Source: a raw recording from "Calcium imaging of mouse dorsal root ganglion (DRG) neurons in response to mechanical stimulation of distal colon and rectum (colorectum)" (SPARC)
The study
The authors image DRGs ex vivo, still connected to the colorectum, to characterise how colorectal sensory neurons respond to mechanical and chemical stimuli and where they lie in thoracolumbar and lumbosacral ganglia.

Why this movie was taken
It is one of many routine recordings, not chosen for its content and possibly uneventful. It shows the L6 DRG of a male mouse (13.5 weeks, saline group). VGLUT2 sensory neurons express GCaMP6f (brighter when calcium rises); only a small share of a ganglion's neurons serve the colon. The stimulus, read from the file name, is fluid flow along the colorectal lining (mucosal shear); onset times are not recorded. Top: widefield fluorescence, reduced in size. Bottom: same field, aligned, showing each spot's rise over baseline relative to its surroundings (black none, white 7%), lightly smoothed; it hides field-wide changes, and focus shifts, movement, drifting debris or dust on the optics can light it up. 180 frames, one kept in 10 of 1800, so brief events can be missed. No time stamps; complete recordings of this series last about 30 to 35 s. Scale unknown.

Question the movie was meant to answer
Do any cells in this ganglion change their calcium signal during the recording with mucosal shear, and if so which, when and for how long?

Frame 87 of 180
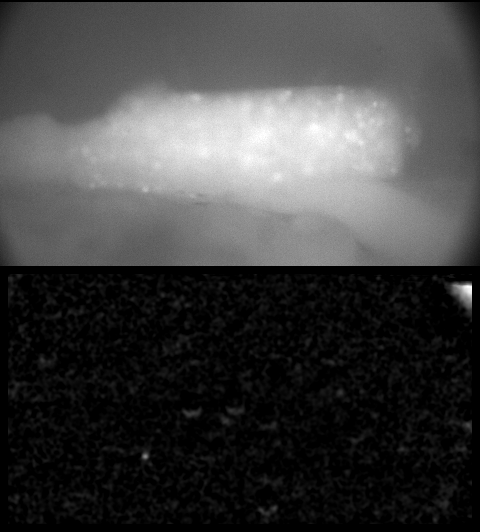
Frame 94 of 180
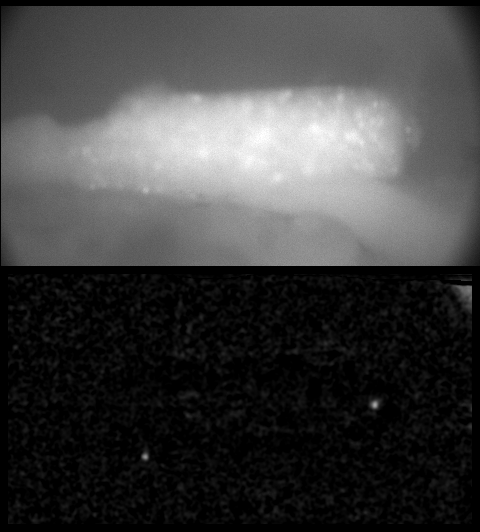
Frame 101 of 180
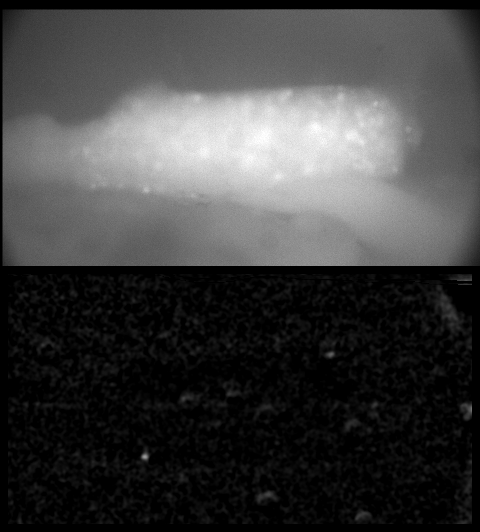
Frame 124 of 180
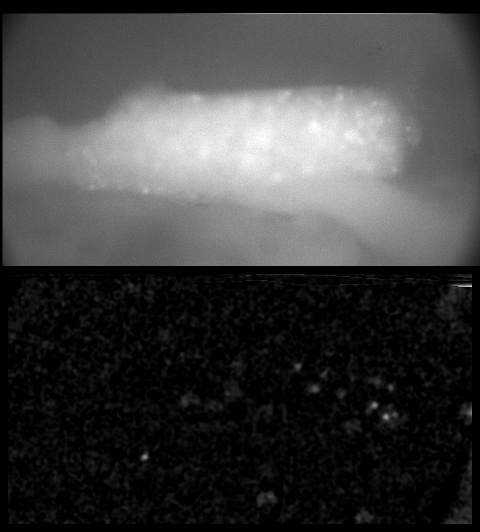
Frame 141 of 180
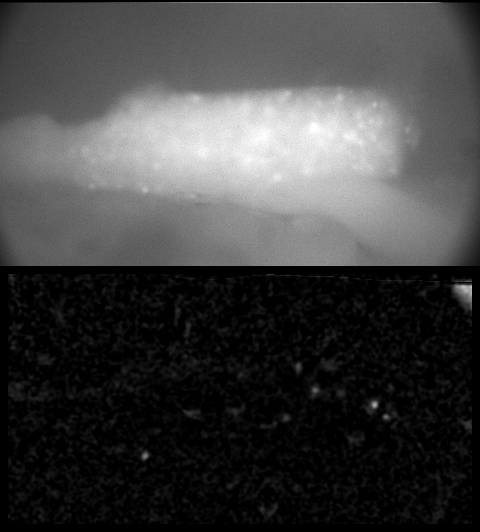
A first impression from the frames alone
A blunt-end neuron turns on and off repeatedly, once while almost every other blunt-half cell is silent. Seen: the same site is raised in separate episodes (about frames 35-63, 88-102, 113-131 and 134-149). The frame 88-102 episode has a sharp onset, a plateau and a decay, with no similar rise in adjacent somata, and the preparation is near its resting alignment at onset, so displacement explains it poorly. It is also the last blunt-half cell to go quiet after the movement stops. Known: GCaMP6f follows spike trains on this time scale. Inference: intermittent bursting during a maintained stimulus, repeated local contraction or fluid slugs at its ending, or spontaneous bursting. This is the best candidate for real firing in the movie.

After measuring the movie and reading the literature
One gut-ganglion neuron fires in separate spells
While fluid ran along the bowel lining, one nerve cell in a mouse sensory ganglion switched its calcium signal on and off at least four times, once when its active neighbours were mostly quiet; the signal is real, but whether the flow caused it could not be shown.

The test that matters most for the biology came out against it: this cell's activity is not demonstrably tied to the flow period (circular-shift p=0.28), although the same test picks out 5 of 9 other active sites. What stands is narrower: one neuron in one movie has real, separated calcium episodes.

Measured in the deposited fluorescence with its surround subtracted, the cell has four main episodes, at frames 44-64, 90-102, 115-132 and 137-149, plus small rises near 35, 69 and 162. The first is a bump followed by the main rise, and the pause before the fourth is incomplete. The cleanest, at 90-102, lifts the soma about 5% while the ring stays flat. None of 100 static bright spots matches it in any episode, and other soma and ring sizes give the same picture. All four sit on one spot with one area. Keeping one frame in ten cannot create episodes confined to a soma: a beat with fast movement should disturb other bright cells too. The trace also ignores shift and residual misalignment; sharpness is weakly related at most (0.38 over frames 81-110). The processed lower panel only located sites.

The neighbours are mostly quiet during that episode: 8 of 9 chosen active sites stay at or below 0.40 of their range, one reaches 0.50. No wider anticorrelation exists. The reader's claim that it is the last cell to go quiet fails: it ties with another.

Spiking is inferred. At the record's nominal, uncertain 60 frames per second, each episode rises in 0.7-1 s and lasts 2.3-3 s, against about 1.3 s for one spike in the source paper, where shear usually evokes spikes below 2 Hz. A short, low-rate train fits.

The cause is untested. Movement runs from frame 9 to about 140, probably the flow period, since a second shear recording shows the same window. All four episodes begin inside it and the last decays as it ends. But that window is 73% of the movie, only 8 frames precede it, the first clear response is late, and a small rise follows its end. Intermittent local drive and ongoing firing are about equally likely. No no-flow run exists. The pattern repeats in 0 of 3 other movies of this ganglion, only one of which is a fair, same-plane test, with a different stimulus.

The nearest paper opened, PMC7991386, covers low-rate shear responses; spontaneous DRG activity is also known. Left as new is one cell's on-off pattern, and the paper's trace figure could not be seen. Full-rate traces with logged flow, a no-flow control and colon video would decide.

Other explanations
1. Ongoing intermittent firing unrelated to flow, possibly a non-colonic neuron: about 45%. For: failed window test; no correlation with the other active cells (-0.10, p=0.56), though that is only absence of a detected link; the post-movement rise; key episode in the population lull. Against: above 1.5% in 48% of frames inside the window, 23% of frames 151-180 and 0 of 8 before it; decay at movement end. Not separable without a no-flow run.
2. Local wall contractions at the ending: a sub-case of flow- or wall-related drive. The last main peaks are 26 and 21 kept frames apart (about 4.3 and 3.5 s if 60 frames/s); rat colon ripples run 6-14 per min, 4.3-10 s. Two intervals, one outside that range, in another species: no test.
3. Focus, movement, dust, or a slow beat from keeping 1 frame in 10 of a fast movement: about 4%. Such effects should also modulate static bright spots; 0 of 100 do so alike.
4. Decoding or display: about 1%; seen in deposited fluorescence, no saturation.
5. Two overlapping cells: not excluded in widefield, but peak and area are alike in every main episode.

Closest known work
Nearest, opened: PMC7991386 (parts). Same laboratory, preparation, indicator and stimulus; low-rate shear-evoked transients and response classes. Left as new: only the description of one cell's separated episodes, one in a lull of the others; not found in the text read, figures unseen.
PMC6513768 (opened, parts): same preparation; L6 mucosal and muscular-mucosal afferents, single-spike transients >3% back to baseline in 1-2 s, and, from earlier single-fibre work, only a few spikes to seconds-long threshold stimuli. Fig. 3C caption names a typical shear response, not seen. No separated episodes described.
PMC11017743 (opened, passages): spontaneous activity in L4 DRG by GCaMP6s in vivo, 7.9% of neurons in saline controls; ongoing activity is ordinary. Different ganglion, indicator and setting.
PMC3618275 (opened, passages): rat colon ripples 6-14/min; bears only on contractions.
PMC3791392 (found, not opened): stretch-activated firing of spinal afferent endings in mouse colon.

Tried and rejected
Flow dependence by circular shift: not supported for this cell, p=0.28.
'Last cell to go quiet': dropped; tied with (123,315) at frame 147.
'All others silent': narrowed; one of nine sites reaches 0.50 of its range.
Anticorrelation with the population: none detected, -0.10, p=0.56.
Movement, focus or subsampling beat: poor fit on shift, alignment, sharpness, ring and 100 bright spots.
Alternation with neighbour (150,386): both are on at 116-128; +0.20.
Fixed rhythm: too few, uneven cycles; the 26.9-frame spectral peak covers 60 frames.
Repeat in the same-plane distension movie: +1.76% at frames 15-35 (sham SD 0.38, 0 of 300 as large), but the map is diffuse and its peak 2 px off; not counted.
Falls at the target during high-pressure steps: field shifts and refocuses; not interpreted.

